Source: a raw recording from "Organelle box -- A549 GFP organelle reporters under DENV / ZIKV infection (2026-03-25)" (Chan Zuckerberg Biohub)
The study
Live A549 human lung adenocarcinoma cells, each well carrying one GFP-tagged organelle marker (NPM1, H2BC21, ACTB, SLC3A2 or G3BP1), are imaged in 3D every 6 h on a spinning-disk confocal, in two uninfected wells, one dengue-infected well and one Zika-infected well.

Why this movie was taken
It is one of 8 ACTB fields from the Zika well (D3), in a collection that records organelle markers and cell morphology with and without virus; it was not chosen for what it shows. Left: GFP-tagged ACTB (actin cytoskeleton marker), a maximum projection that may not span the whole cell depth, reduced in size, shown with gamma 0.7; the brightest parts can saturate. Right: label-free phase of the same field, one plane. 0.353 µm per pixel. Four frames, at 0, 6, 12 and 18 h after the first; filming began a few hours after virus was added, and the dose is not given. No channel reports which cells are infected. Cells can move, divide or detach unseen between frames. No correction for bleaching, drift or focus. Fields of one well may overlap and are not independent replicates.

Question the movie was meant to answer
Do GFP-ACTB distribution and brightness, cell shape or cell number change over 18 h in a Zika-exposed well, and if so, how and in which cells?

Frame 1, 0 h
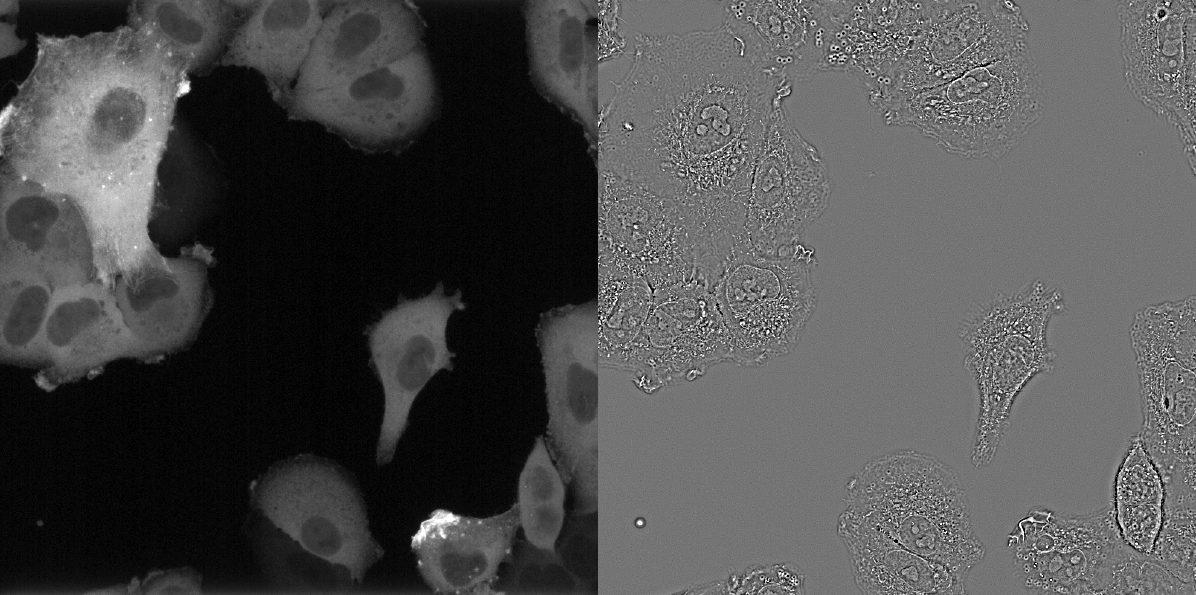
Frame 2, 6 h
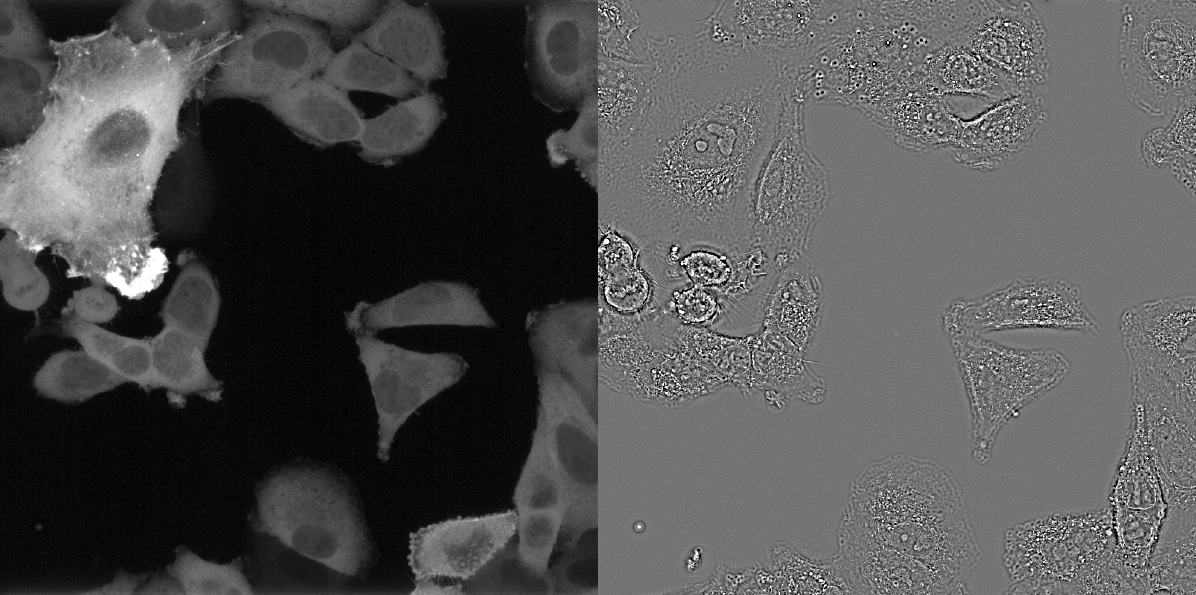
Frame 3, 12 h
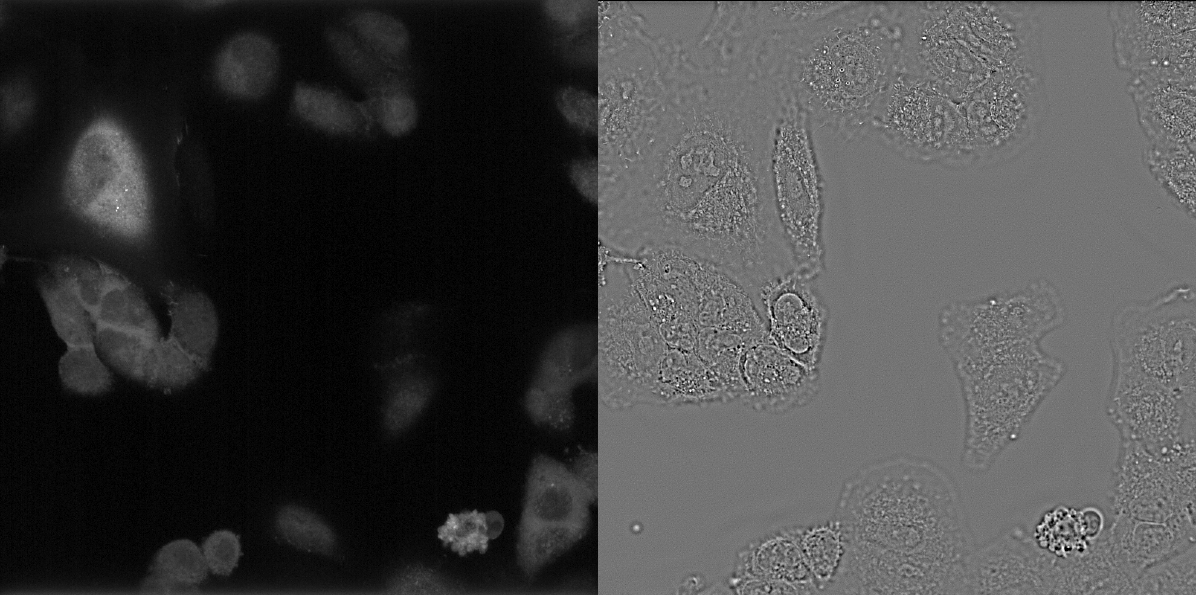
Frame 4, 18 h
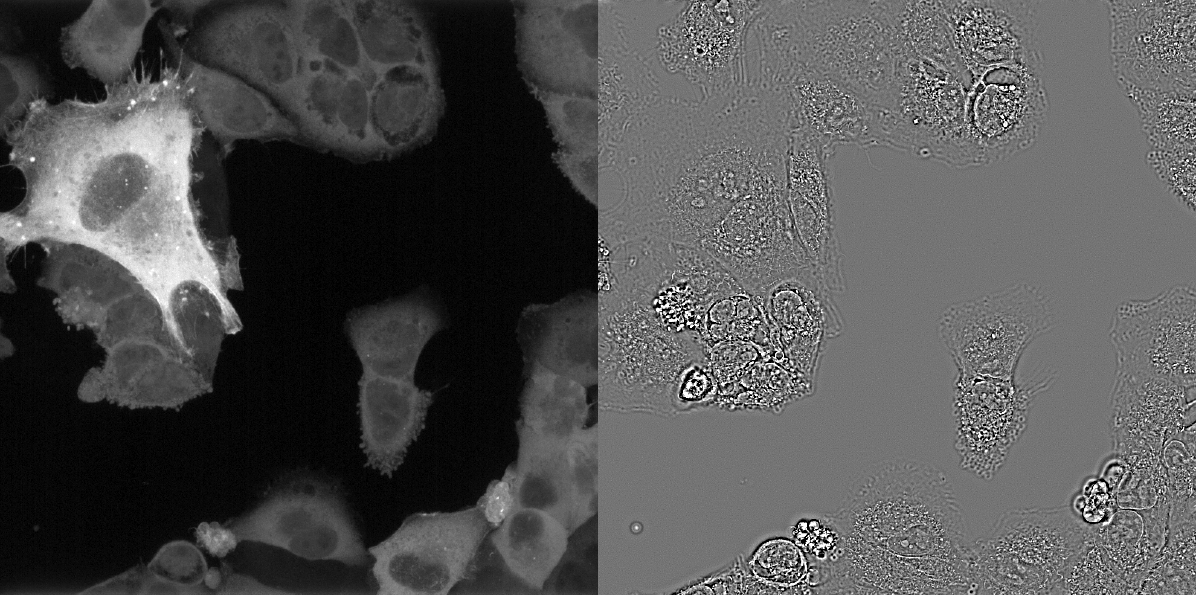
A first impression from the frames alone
A granular zone that excludes actin forms beside one nucleus by 18 h. Seen: at 18 h the cell carries a zone about 12 µm across with GFP near the nuclear level, granular phase texture and no nucleoli. It was absent at 6 h, and 12 h is not readable because the GFP projection sits too high. Known: Zika gathers ER into perinuclear replication compartments, often on one side of the nucleus. Guess: such a compartment displaces the actin-rich cytoplasm. An enlarged Golgi or lysosome cluster, a large vacuole, or a second nucleus without visible nucleoli would look similar. If it is viral, actin exclusion would give a live readout of infected cells in a well that has no infection marker.

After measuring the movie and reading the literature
Actin-poor patch beside one Zika-exposed cell's nucleus
In one Zika-exposed lung cell, a 9-micrometre patch with about a third less GFP-actin than the cytoplasm is seen beside the nucleus at 18 hours but not at 6; by eye, clear patches lay beside 10 of about 40 nuclei in one dengue field, 5 of about 94 in three Zika fields and 0 of about 69 in two uninfected fields, and whether virus causes them is untested.

The tests that would settle the viral reading cannot be run here: no channel marks virus, ER, Golgi or DNA, and only projections are given. The automatic test that I could run found no clear difference, 10 hits for 47 nuclei in virus fields against 10 for 51 in uninfected ones at 18 h, and missed the target, so it is not valid evidence either way.

The observation itself holds, in one cell. At 18 h a bounded patch lies against the upper-left side of the nucleus of the broad cell at the lower margin. It covers about 69 µm2, 9.4 µm across. GFP-actin there is 67-70% of surrounding cytoplasm. Phase shows no nucleoli or rim, and granules like those of the cytoplasm. At 0 and 6 h that side was as bright as or brighter than other cytoplasm; 12 h is unreadable. A maximum projection does not create dips, but one spanning part of the depth could reveal an older patch after a height change, so formation after 6 h is inferred.

I scored shuffled tiles with labels hidden, having seen the whole frames. Clear zones at 18 h: 10 of about 40 nuclei in one dengue field, 5 of about 94 in three Zika fields, 0 of about 69 in two uninfected fields. Dengue differs from uninfected (p = 2e-5); Zika clear calls do not reliably (p = 0.07, and 0.21 against Zika at 0 h), although clear plus doubtful calls do (14/94 against 1/69, p = 0.004). One Zika field had one clear zone at both times. Three measured dengue zones gave 0.77, 0.86 and 1.06 of cytoplasm, so one had no deficit. Cells in a field are not independent and each condition is one well.

My best explanation, about even odds for this cell, is viral ER gathered beside the nucleus, taking the place of actin-rich cytoplasm. Zika main replication compartments are perinuclear and 50-300 µm2, and in A549 cells replication vesicles gather on one side of the nucleus. Against it, mitochondria are excluded from Zika factories in electron micrographs while this patch has ordinary granularity, and published F-actin moves toward the perinuclear region. Clustered Golgi, lysosomes, mitochondria or a stress aggresome is the main rival.

The compartment is known, with PMC10754076 nearest. What remains as possibly new is its actin-poor image, pending viral antigen staining with organelle and DNA stains, z-stacks and more uninfected wells.

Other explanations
1. Clustered or enlarged Golgi, lysosomes or mitochondria, or a general stress aggresome: about 30%. For: position; ordinary granular phase. Against: 0 clear cases in about 69 uninfected nuclei at 18 h, though weak juxtanuclear granular patches occur there. No organelle stain: untested.
2. Height, projection depth or overlap by a neighbour, including a patch present earlier but not captured: about 10%. Against: bright cytoplasm borders its free sides and the nucleus is sharp. Needs z-stacks.
3. Second nucleus or micronucleus: about 7%. Against: no nucleoli or rim, GFP above the real nucleus, none seen at 6 h. DNA untested.
4. Large vacuole: about 3%. Against: granular, GFP about 70% of cytoplasm; smooth rimmed vacuoles in other Zika cells look different.

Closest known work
Nearest: PMC10754076 (opened in passages). Zika and other flaviviruses concentrate ER in perinuclear main replication compartments of 50-300 µm2, in over 80% of infected cells at 32 h; motion independent of actin. Same place and size range; it uses an ER label, and the passages read report no actin-poor image. 
PMC13288479 (opened in passages): Zika and West Nile replication vesicles cluster on one side of the nucleus in A549, at the MTOC, in a vimentin cage. Same cell line and geometry; no actin deficit in passages read.
PMC13517270 (opened in passages): Zika forms a toroidal ER compartment beside the nucleus; NS3 makes a similar structure.
PMC8435300 (opened in passages): EM of Zika factories that mitochondria surround but do not enter. Supports displacement, but the patch here has cytoplasm-like granules.
PMC10766649 (opened in passages): Zika relocates F-actin toward the perinuclear region at 24 h. Apparent contrast; it stains F-actin, whereas GFP here looks largely diffuse.
PMC8699624 (not opened; abstract start): toroidal Zika viroplasm with microtubules at core and surround.
Left as new: only the GFP-actin-poor image of such a zone, if the zone is viral, which is untested.

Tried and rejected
Automatic basin detection: at 18 h 10 hits/47 nuclei in virus fields and 10/51 in uninfected (7/47 and 5/51 at the wider setting); it missed the target and the inspected hits were mostly gaps and overlaps. It shows no clear difference and, failing its positive control, cannot count as a true negative. Tracking dengue zones to 12 h: a few similar patches may exist, but matching across 6 h was not secure. The bright Zika cell at upper left had a dusky patch at 0 h and a textured lobe at 12 h, so it is not a clean new appearance. Smooth vacuoles in Zika fields were kept separate. B3 uninfected movies have no GFP and were not opened; the movie limit was used.

